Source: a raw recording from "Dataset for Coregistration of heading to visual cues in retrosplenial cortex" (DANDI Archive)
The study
The authors image calcium activity in mouse retrosplenial cortex, in local neurons or incoming axons, while a motor turns an air-floated circular chamber with wall cues around an awake head-fixed mouse. The mouse walks with the floor, so its heading relative to the cues changed while its head stayed still. They ask how this region relates the sense of heading to visual landmarks.

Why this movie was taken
It is one of many recordings, not chosen for what it shows; this session is labelled 'light fade' (some sessions alternated light and darkness), but the lighting during this clip is not recorded. Male mouse SKKS088 (TITL-GCaMP6s, Slc17a7-Cre); two-photon fluorescence of excitatory cell bodies and neuropil expressing GCaMP6s, brighter when a neuron fires. One panel, 1.82 µm per pixel, about 690 µm across. 180 frames, 0.3 s apart (0 to 53.7 s), each averaging 3 raw frames, so brief events are blurred; lightly smoothed, fixed contrast, no motion or bleaching correction; may be rotated or mirrored. Chamber still 0.0 to 3.8 s (heading about -130°), then turning at about 20°/s to the end; full turns completed at 22.5 and 41.0 s.

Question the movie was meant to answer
Does the activity of individual cells or neuropil change between stillness and rotation, and does it relate to heading across turns?

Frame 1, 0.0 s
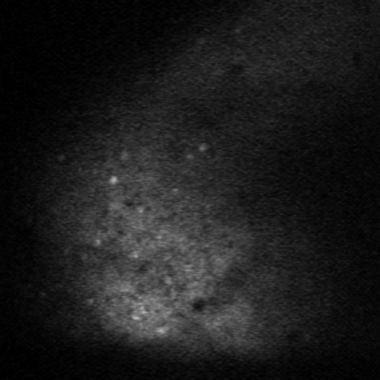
Excitatory neurons of the retrosplenial cortex, together with the dendrites and axons packed between them, carry the calcium sensor GCaMP6s here. Spikes open voltage-gated calcium channels, the sensor binds the incoming calcium, and the cell brightens within a few hundred milliseconds, then fades over a second or more. In other work, this region receives head-direction signals from the anterior thalamus and visual input from visual cortex, and some of its neurons fire at preferred headings. Turning the chamber around the head-fixed mouse changes its heading relative to the wall cues with little vestibular drive, so the test is whether cells respond to rotation itself or recur at the same heading on each turn. At about 20°/s, sensor decay will smear a response over tens of degrees.

The chamber is now still, near -130°. A sparse set of compact spots about 15 µm across, the size of cell bodies, stands out from diffuse neuropil fluorescence; they could be firing or simply have high resting fluorescence, which one frame cannot separate. The large dark round gap is probably a blood vessel, and smaller dark spots are probably nuclei, unlabelled cells or capillaries. The dim surroundings probably reflect poor optical access or expression, not silent cortex.

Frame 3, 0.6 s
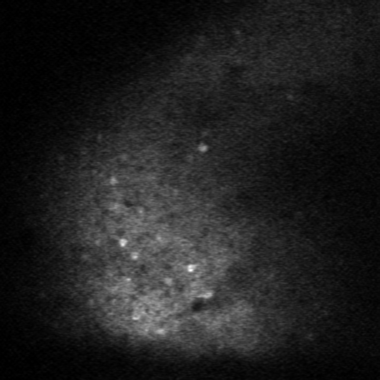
A few excitatory neurons are firing while the chamber is still, so retrosplenial activity here does not require rotation. Two cell bodies that barely stood out from the neuropil, one on the left of the bright area and one above the vessel gap, brighten at 0.3 s and further by 0.6 s. This stepwise rise fits GCaMP6s binding calcium during short spike bursts. An elongated structure beside the vessel brightens along with them, perhaps a soma with a dendrite or two touching cells.

Meanwhile, the brightest cell of the first frame dims by about a quarter, so it was probably in the decay of an earlier transient rather than simply having high resting fluorescence. The neuropil, including its dim distant part, brightens by roughly a sixth over the same half second. That may be a small shared rise in activity or a slight focus shift, but it is far too small to explain cells that stand out several times more strongly. These cells could be signalling the current heading near -130°, or ongoing internal or movement-related activity; a fixed heading cannot separate these.

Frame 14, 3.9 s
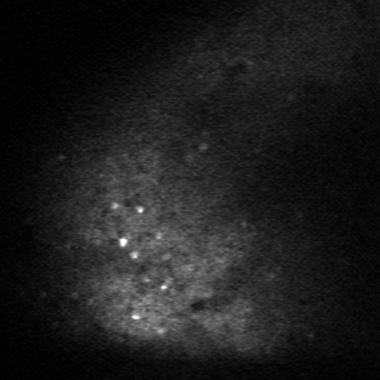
While the chamber is still, different excitatory neurons become active at a fixed heading, so heading alone cannot explain these changes. By 1.2 s, a pair of cells toward the upper part of the bright area and another between the centre and the vessel gap have brightened. They stay bright through 3.3 s, longer than expected from one brief burst, so they probably keep firing. The lower neighbour of the left cell jumps at 1.8–2.1 s and stays bright. The left cell brightens further by 2.4 s and holds, as does one near the lower edge, while a body touching the left cell is distinct only around 0.9–1.5 s.

The cell above the vessel gap and the elongated structure beside it lose about half their signal by 2.1–2.7 s, as expected when spiking stops and calcium is cleared. The staggered timing and steady vessel gap favour firing over focus drift, though a small shift could contribute. Arousal, walking attempts or internal dynamics could drive this. Rotation has only just begun, so the slight dimming at 3.9 s, shared with the neuropil, is not evidence of a rotation response.

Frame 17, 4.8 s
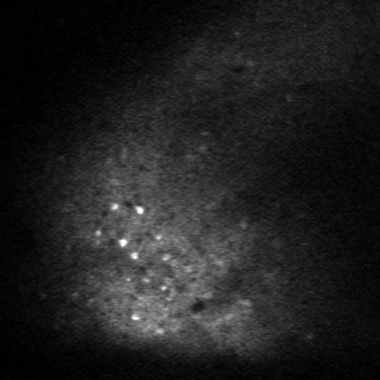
Retrosplenial activity changes cell by cell as rotation begins, with no surge across the population. A cell near the left margin of the bright area emerges from the neuropil at 4.5 s and strengthens by 4.8 s, with a fainter body just below it. The right member of the upper pair brightens again, so its dimming at 3.9 s did not mark a lasting shutdown. A cell near the centre rises by 4.5 s and then levels off, while the one between it and the lower edge fades, probably as its firing slows. The long-active left and lower cells hold, and the neuropil changes little.

The newly lit cells probably began spiking around or just after rotation onset, but visual motion, forced stepping, arousal or up to 20° of heading change could each drive them, as could chance. The vessel gap also looks rounder, so tissue movement may contribute. A heading response should recur after 22.5 and 41.0 s; an onset response should not.

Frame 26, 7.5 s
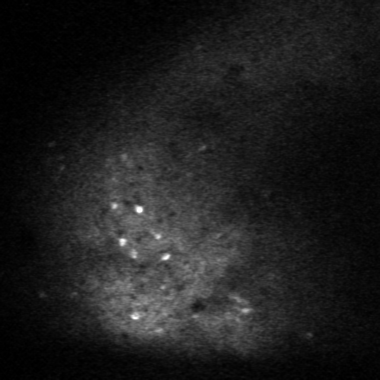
The active set changes as the chamber turns, with some excitatory neurons falling silent as others start firing. The left-margin cell that lit at rotation onset fades from 5.4 s and is lost in the neuropil by 6.6 s, so its burst was brief. The cell between the centre and the vessel gap also keeps fading.

From 6.6 s, about 55° into the turn, two central neurons brighten, the lower one well above its 4.8 s level by 7.2 s. A cell-like body beyond the vessel also brightens, while the cell just below the long-active left cell dims. These opposite changes favour individual firing over a common focus shift, though that dimming cell changes shape, so a small shift may contribute.

The upper pair, left and lower cells stay bright across stillness and rotation, suggesting weak heading dependence so far. If the central pair is heading-tuned, it should brighten again near 25–26 and 44–45 s.

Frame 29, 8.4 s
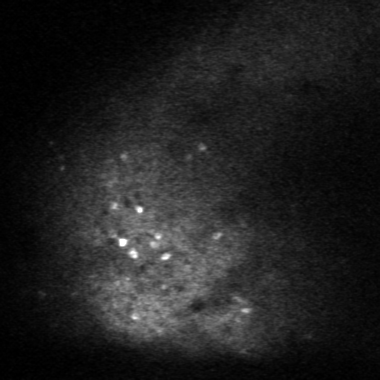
More retrosplenial neurons join the active set about 75–90° into the turn, while others decline. The long-active left cell brightens at 7.8 s and again by 8.1 s, consistent with renewed spiking adding calcium to an already raised level. That weakens my earlier view that its steady signal meant little dependence on heading. A thin process beside it, probably a proximal dendrite, shows most clearly at 7.8 s.

Its lower neighbour strengthens at 8.4 s, when a new body also appears just below the upper central cell. Two others, one above the main bright area and one toward its far edge from the left cell, build over several frames. The cell near the lower edge dims, probably as firing slows, and the neuropil shows no general surge.

Dark spots and the vessel gap change subtly, so slight focus movement may contribute, especially to the single-frame appearance. Heading tuning predicts recurrence near 27 and 45 s.

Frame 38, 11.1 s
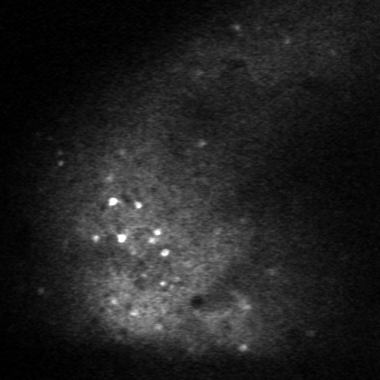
Different retrosplenial neurons take over as the turn passes from about 90° to 140°. The left member of the upper pair, already faintly visible, rises by 10.8 s and sharply at 11.1 s, as expected from a fresh spike burst. A cell at the left margin emerges at 9.6 s and builds in steps to 11.1 s, so it probably fires repeatedly. Meanwhile, the long-active left cell's lower neighbour and the cell toward the far edge fade into the neuropil, probably as spiking stops and calcium is cleared.

The body that appeared below the upper central cell at 8.4 s strengthens and persists, so I now favour firing over the momentary focus shift I suggested. By 11.1 s, however, cells and vessel gap have moved together by about 8 µm, and several faint distant bodies appear, so tissue movement could explain part of that late change. Heading-tuned versions of the new responses should recur near 28–30 and 47–48 s.

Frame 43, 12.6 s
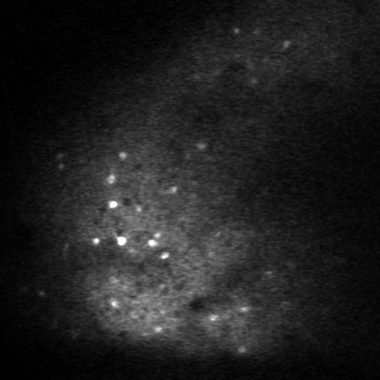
The active set keeps changing cell by cell from about 140° to 170° into the turn. The upper pair's long-active right member begins fading by 11.7 s and is close to the neuropil at 12.6 s, as expected when spiking slows and calcium is cleared; its left partner stays bright. In the touching central pair, the upper cell dims while its lower neighbour brightens by 12.3 s, which favours independent firing over a common focus change.

A cell above the main bright area builds from 11.7 s, and one below and left of it strengthens at 12.6 s. A third, with a possible dendrite, emerges between 11.7 and 12.0 s, and a body beside the vessel lights at 12.3 s. The left cell keeps its high signal, probably through continued spiking. The neuropil, near and distant, peaks slightly at about 11.4 s and then recedes. Tissue displacement peaks at 11.7 s and partly reverses by about 6 µm at 12.0 s, so movement probably contributes to that shared change and could help reveal the later bodies. Heading-tuned responses should recur near 30–31 and 49–50 s.

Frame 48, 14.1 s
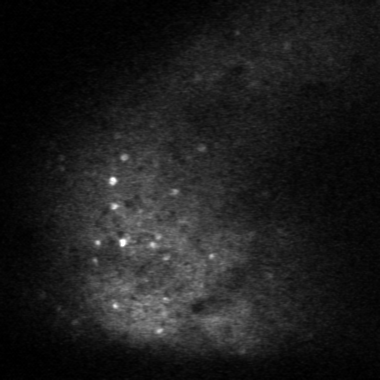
The population keeps turning over one cell at a time as the turn passes from about 170° to 200°. The cell below and left of the one above the main bright area jumps in brightness at 12.9 s and stays high, as expected from a strong burst whose calcium is slow to clear. Meanwhile the long-bright left member of the upper pair fades steadily, and so does the lower cell of the touching central pair, probably as their firing slows. The central cell below that pair loses about half its signal between 12.6 and 13.5 s, as GCaMP6s would after firing stops, so no focus change is needed to explain it.

A body above the vessel gap emerges from 12.9 s and persists, while a fainter one below the left-margin cell appears at 13.8 s. The bodies beside and beyond the vessel fade along with distant ones, and the gap changes shape at 14.1 s, so tissue movement could explain that shared loss. The neuropil shows no surge. Heading tuning predicts that the new responses return near 31–33 and 50–51 s.

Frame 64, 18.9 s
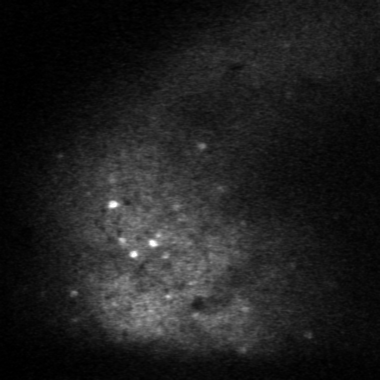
Several retrosplenial neurons that fired earlier in this turn fire again about 215° to 290° into it, which weakens a simple single-heading account for them. The long-active left cell's lower neighbour, earlier bright near 90°, returns by 15.0 s and stays bright, probably through continued spiking, while the left cell itself fades mostly by 17.4 s. The upper pair's left member, after dimming, jumps at 18.0 s and holds, as expected from a fresh burst. The cell below and left of the one above the main bright area decays gradually, and both lower cells fade.

The touching central pair and a nearby body fade gradually to a minimum near 16 s and become distinct again by 17.4 s. The tissue hardly moves sideways meanwhile, so a pause in firing is the likelier cause, though a small focus shift is possible. The pair's lower cell then brightens to about its 12.6 s level by 18.9 s, which is new firing. The neuropil does not surge. If heading contributes, the 15 s response should recur near 34 and 52 s, and the 18–19 s responses near 37 s.

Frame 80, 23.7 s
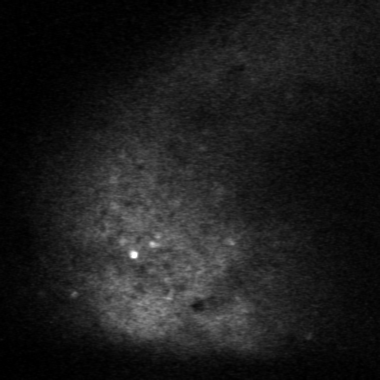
The active set thins to one dominant neuron as the chamber completes its first turn, and returning to the starting heading does not restore the earlier pattern. The left cell's lower neighbour dips at 19.8 s, then jumps by 20.1 s to the top of the display range and stays there, probably through renewed bursts. Because it has now been active for about 170° of turning, narrow heading tuning is unlikely.

The upper pair's left member fades steadily from 20.4 s, and the touching central pair's lower cell is dim by 22.2 s, as expected when firing slows and calcium is cleared. That central cell and its partner recover modestly afterwards, while a body toward the far edge emerges by 23.7 s.

Just past 22.5 s, the upper pair's right member and the left and lower cells, bright near this heading before, stay dim, and the left margin shows no clear new rise. Heading alone therefore cannot set their activity; ongoing state, movement or lighting could contribute. The left-margin response at rotation onset still fits an onset effect or chance.

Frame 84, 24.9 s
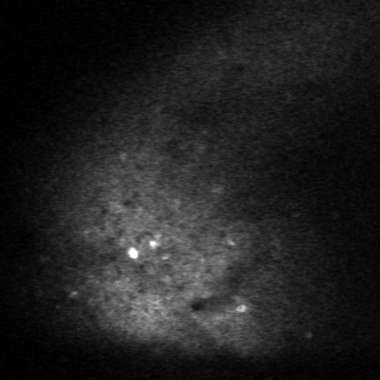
One vessel-side response returns early in the second turn, the first hint of repetition across turns. The cell body beyond the vessel builds from 24.0 s to 24.9 s, about 25° to 45° into this turn. A body at almost the same place brightened near 50–55° on the first turn; this is probably the same cell. It now shows a bright rim around a darker centre, as expected from calcium-bound GCaMP6s in cytoplasm around a nucleus.

The touching central pair's lower cell stays modest, then jumps at 24.9 s. On the first turn it rose later, at about 85°, and fired again near 290°, so this is not a clear return. The two central cells that did brighten near 55° before, the pair's upper cell and the one below the pair, so far show little; the lower one is faintly visible at 24.9 s.

The left cell's lower neighbour remains at the top of the display range, probably through continued spiking, further weakening narrow tuning for it. The neuropil does not surge.

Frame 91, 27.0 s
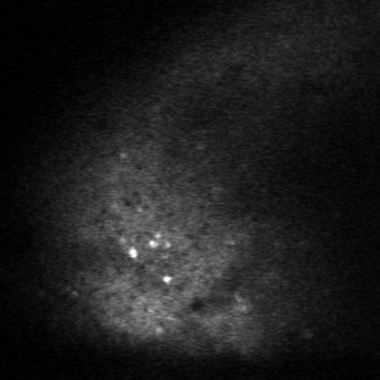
A strong burst in one excitatory neuron dominates about 50° to 90° into the second turn. A cell between the centre and the vessel gap emerges at 25.2 s, climbs steeply by 25.8 s and stays bright to 27.0 s, probably sustained by repeated spikes plus slow calcium clearance. It lies about one cell width, 15 µm, from the nearby cell that fired while the chamber was still. That earlier cell stays dark now, so these are two neighbours and the pattern has not simply repeated.

The touching central pair gives partial support for repetition. Its upper cell becomes distinct from 25.5 s, as it did near this heading on the first turn, while its lower cell stays active despite a dip at 26.4 s. A small body beside them appears at 25.5 s and flickers; it was silent on the first turn. The upper pair's right member relights briefly from 25.2 to 25.8 s, at a heading where it was bright before, though it was then bright across much of the turn. The cell beyond the vessel peaks at 25.2 s and fades.

The left cell's lower neighbour stays bright. The left cell is only faint at 27.0 s, so its predicted strong return has not yet appeared.

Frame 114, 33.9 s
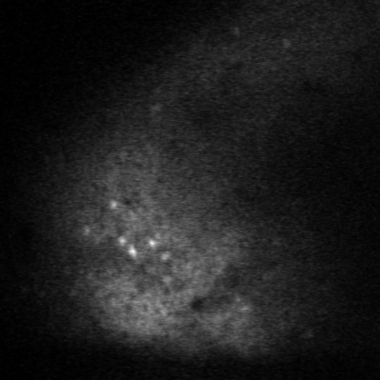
Several neurons fire again during the second turn, but few keep their first-turn timing. The central cell below the touching pair rises from 28.2 s, is bright from 28.5 to 31.5 s, then declines. That is about 110° to 175° into the turn; on the first turn it rose near 50°, so only the later part overlaps. The upper pair's left member reappears by 31.5 s and peaks near 32.7 s, about 195° into the turn. It burst in roughly this half of the first turn, but it was also active through most of that turn, so this is weak evidence for tuning. A small cell left of the vessel gap lights briefly at about 31.8–32.4 s, near 180°, where it was faintly visible before. The upper cell that burst near 170° on the first turn stays dark.

Other cells fit less well. The left cell returns by 28.2 s, later than predicted, and its lower neighbour stays active straight through its earlier quiet stretch. The cell between the centre and the vessel gap decays gradually, probably as firing slows. The pair's lower cell weakens by 30.6 s, then jumps at 32.7 s, near where it previously faded. Softer cell outlines at 33.9 s suggest that defocus adds to the latest dimming.

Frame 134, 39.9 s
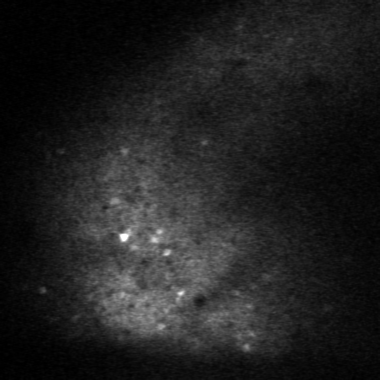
Activity passes between neighbouring retrosplenial neurons late in the second turn, at headings that do not match the first. The left cell's lower neighbour holds until 36.0 s and is nearly lost by 39.9 s, probably as its long firing episode ends. The left cell, faint at 36.0 s, jumps at 36.3 s and again at 37.8 s to become the brightest cell at 39.9 s; on the first turn it was fading or dim in this range. Opposite changes in such close cells favour separate firing over a common focus change.

The central cell below the touching pair brightens again from 36.0 s, peaking near 37.8 s, about 300° into the turn. This weakens a single-heading account for it. The pair's lower cell dims by 36.9 s, missing its predicted return near 37 s, although its upper partner appears at 36.0 s.

A body beside the vessel, faint from 36.3 s, strengthens by 39.9 s. Tissue and vessel gap shift about 7 µm between 39.0 and 39.9 s, and distant bodies have appeared too, so movement may contribute. The neuropil does not surge.

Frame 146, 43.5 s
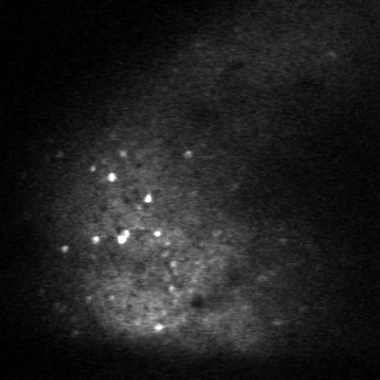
A partly new set of excitatory neurons becomes active as the second turn ends and the third begins, so the starting heading again fails to restore the opening pattern. An upper cell emerges at 40.5 s and is bright by 41.1 s; by position it is the one that burst at 12.9 s. A second upper cell, silent until now, appears by 41.1 s and jumps at 43.2–43.5 s, as a fresh burst would. Both lie beside the original upper pair, which stays dim. The bright lower-edge cell is likewise a neighbour of the one active at the start. Only the left cell and the body touching it, distinct again by 41.1 s, clearly recall the first seconds.

The left-margin cell that fired around 10–14 s returns by 40.8 s, and another farther out builds by 43.5 s; the rotation-onset responder stays dark. The touching central pair's upper cell persists while its lower partner and the cell below fade, favouring separate firing.

Several of these cells were last active around 12–14 s, when the tissue was similarly displaced, so a focus change may have helped expose them. The vessel-side body dims as the tissue shifts back and recovers by 42.0 s as it shifts again. Movement cannot easily explain the later jump of one upper cell. The neuropil does not surge.

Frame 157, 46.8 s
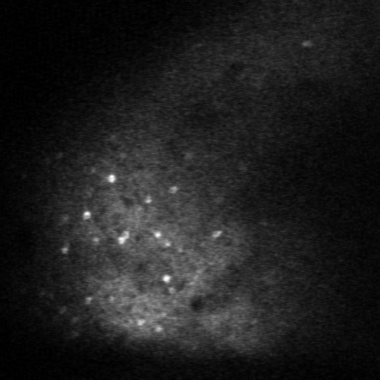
Several excitatory neurons fire at headings where they fired on one earlier turn, about 50° to 110° into the third turn. The small body beside the touching central pair jumps at 44.1 s; it also lit at 25.5–27.0 s, near the same heading, but not on the first turn. The pair's own lower cell stays dark, missing its predicted return. The cell between the centre and the vessel gap emerges alongside it, strengthens by 45.0 s and stays bright, much as in the second turn but not the first. A body toward the far edge peaks near 45.3 s, about 95° in, matching its first-turn peak near 90° but absent in the second. The upper pair's right member is faintly visible until about 45.6 s, also near its second-turn heading. Shared landmark or heading input could explain these partial repeats, but none of the strong ones spans all three turns, so chance remains open.

A bright upper cell and the lower-edge cell fade, and the left cell starts to fade by 46.8 s, although it strengthened here on the first turn. A cell toward the left margin emerges at 45.9–46.2 s and brightens, probably through new spiking. A thin process near the vessel brightens at 44.1 s, then fades; a slight focus shift may contribute. The neuropil does not surge.

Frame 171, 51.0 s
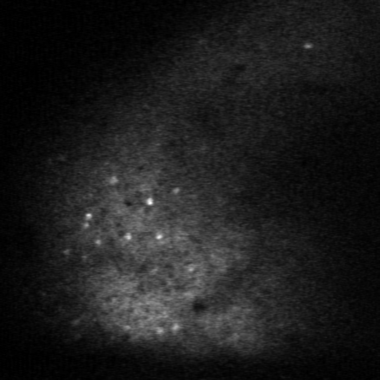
Activity keeps passing between excitatory neurons about 110° to 195° into the third turn. One upper cell, modest until 49.5 s, jumps by 50.1–50.4 s and holds. It also fired around 41–46 s but was silent at this heading on both earlier turns, so it shows no heading-linked repetition. The separate upper cell that burst near 170° on the first turn is instead declining. A small cell left of the vessel gap offers a better match: it brightens at 49.2–49.8 s, about 165° in, as it did near 180° on the second turn and faintly on the first. One weak cell among many could still recur by chance.

Touching neighbours left of centre trade places: the left cell fades while the body touching it from above peaks at 48.9–49.5 s, favouring separate firing over focus. The left cell's lower neighbour stays dark. Toward the margin, a bright cell is joined by a body below it from 47.4 s; both weaken by 51.0 s.

A central cell dims, then fires again by 50.4 s, and a cell above the vessel gap, active in the first second of the clip, relights. The cell between the centre and the vessel gap decays into the neuropil. Tissue shifts about 7 µm, without a neuropil surge.

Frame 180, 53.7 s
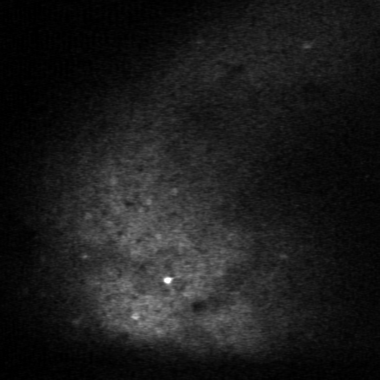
The active set collapses to one strongly firing excitatory neuron, about 195° to 250° into the third turn. Most cells dim together by 51.6 s and then fade into the neuropil, including the upper cell that jumped at 50.4 s, last distinct near 53 s. The neuropil itself, near and distant, dims by roughly a seventh between 50.7 and 51.9 s and stays low. Slower spiking and calcium clearance probably explain much of the cells' fade. So broad a dimming, including diffuse tissue, suggests a shared cause: a lower population drive, a focus change or an optical change.

Meanwhile, a cell between the centre and the vessel gap emerges by 52.8 s and is the brightest by 53.1–53.4 s, as a strong burst would make it. By position, it is the cell that fired near 60–110° this turn, so single-heading tuning is unlikely. The rimmed lower-edge soma that was active at rest and early in the first turn builds alongside, also at a new heading. The left cell's lower neighbour shows no clear return at its predicted 52 s.

Overall, neuropil shows no sustained difference between stillness and rotation apart from this late drop. Individual cells change in both, and partial recurrences do not establish heading tuning.

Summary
Excitatory retrosplenial neurons fire in bursts. Each burst admits calcium, which GCaMP6s reports as a fast rise and a slow fade in the soma. Here a small, shifting subset of cells is active against neuropil that fluctuates by only about a tenth. While the chamber was still (0–3.8 s), several cells lit and faded at different times, including the upper pair and the left cell. Rotation onset brought individual changes but no population surge. During the first turn, different cells took over, such as the central group by 8.4 s and an upper cell at 12.9 s. At 22.5 s, the original heading did not bring back the original active set. The left cell's lower neighbour, active since about 15 s, lasted until about 36 s, and the left cell was brightest at 39.9 s. Around 41–43.5 s a largely different set became active, some of it last seen near 12–14 s; of the opening cells, mainly the left cell and the body touching it returned. After 51 s most cells and the neuropil dimmed, leaving one strongly active neuron by 53.4 s. Tissue shifts of several micrometres complicate some of these changes, especially near 11–12 s and after 39 s.

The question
This movie answers the question only partly. Cells changed during both stillness and rotation, and average neuropil brightness differed little between them until a late drop near 51 s, but under 4 s of stillness is a weak baseline. For heading, repeats are mostly partial. The body beside the touching central pair and the cell between the centre and the vessel gap fired about 50–90° into the second and third turns but not the first, and the latter fired elsewhere at 53 s. A far-edge cell peaked near 90° on the first and third turns only. A small cell left of the vessel gap brightened near 165–190° on all three, faintly on the first. The upper cells bright at 12.9, 32.7 and 50.4 s are three different neurons. When the turns are deliberately misaligned, similar numbers of cells seem to repeat, so chance explains the recurrences as well as tuning does. Against simple tuning, the starting heading did not restore the opening pattern at 22.5 or 41.0 s, and the left cell's lower neighbour stayed active for more than a full turn. Slow or mixed tuning cannot be excluded from three turns.

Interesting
1. The left cell and its lower neighbour tend to exchange activity from about 15 to 40 s: the lower dominates around 21–27 s, the left cell by 39.9 s. Shared inhibition or different inputs could cause this. Confidence is low to moderate, because both were bright for most of the first 10 s and the lower neighbour was silent after 40 s whatever the left cell did. Motion-corrected, demixed traces over many turns would test for anticorrelation; silencing interneurons would test inhibition.

2. Some neurons stay bright for many seconds, notably that lower neighbour from about 15 to 36 s. Repeated spiking sustained by recurrent input or arousal is likely, since one short burst should fade sooner. Confidence is fairly high for the duration and low for the cause. Electrical recording with pupil and walking measurements could separate these.

3. Near 51–52 s many cells and the neuropil dim together, while a cell between the centre and the vessel gap then fires strongly. A change in brain state or lighting could do this, but so could defocus; confidence is low. Aligning activity to logged lighting and behaviour, with a calcium-insensitive second fluorophore to track focus, would help.

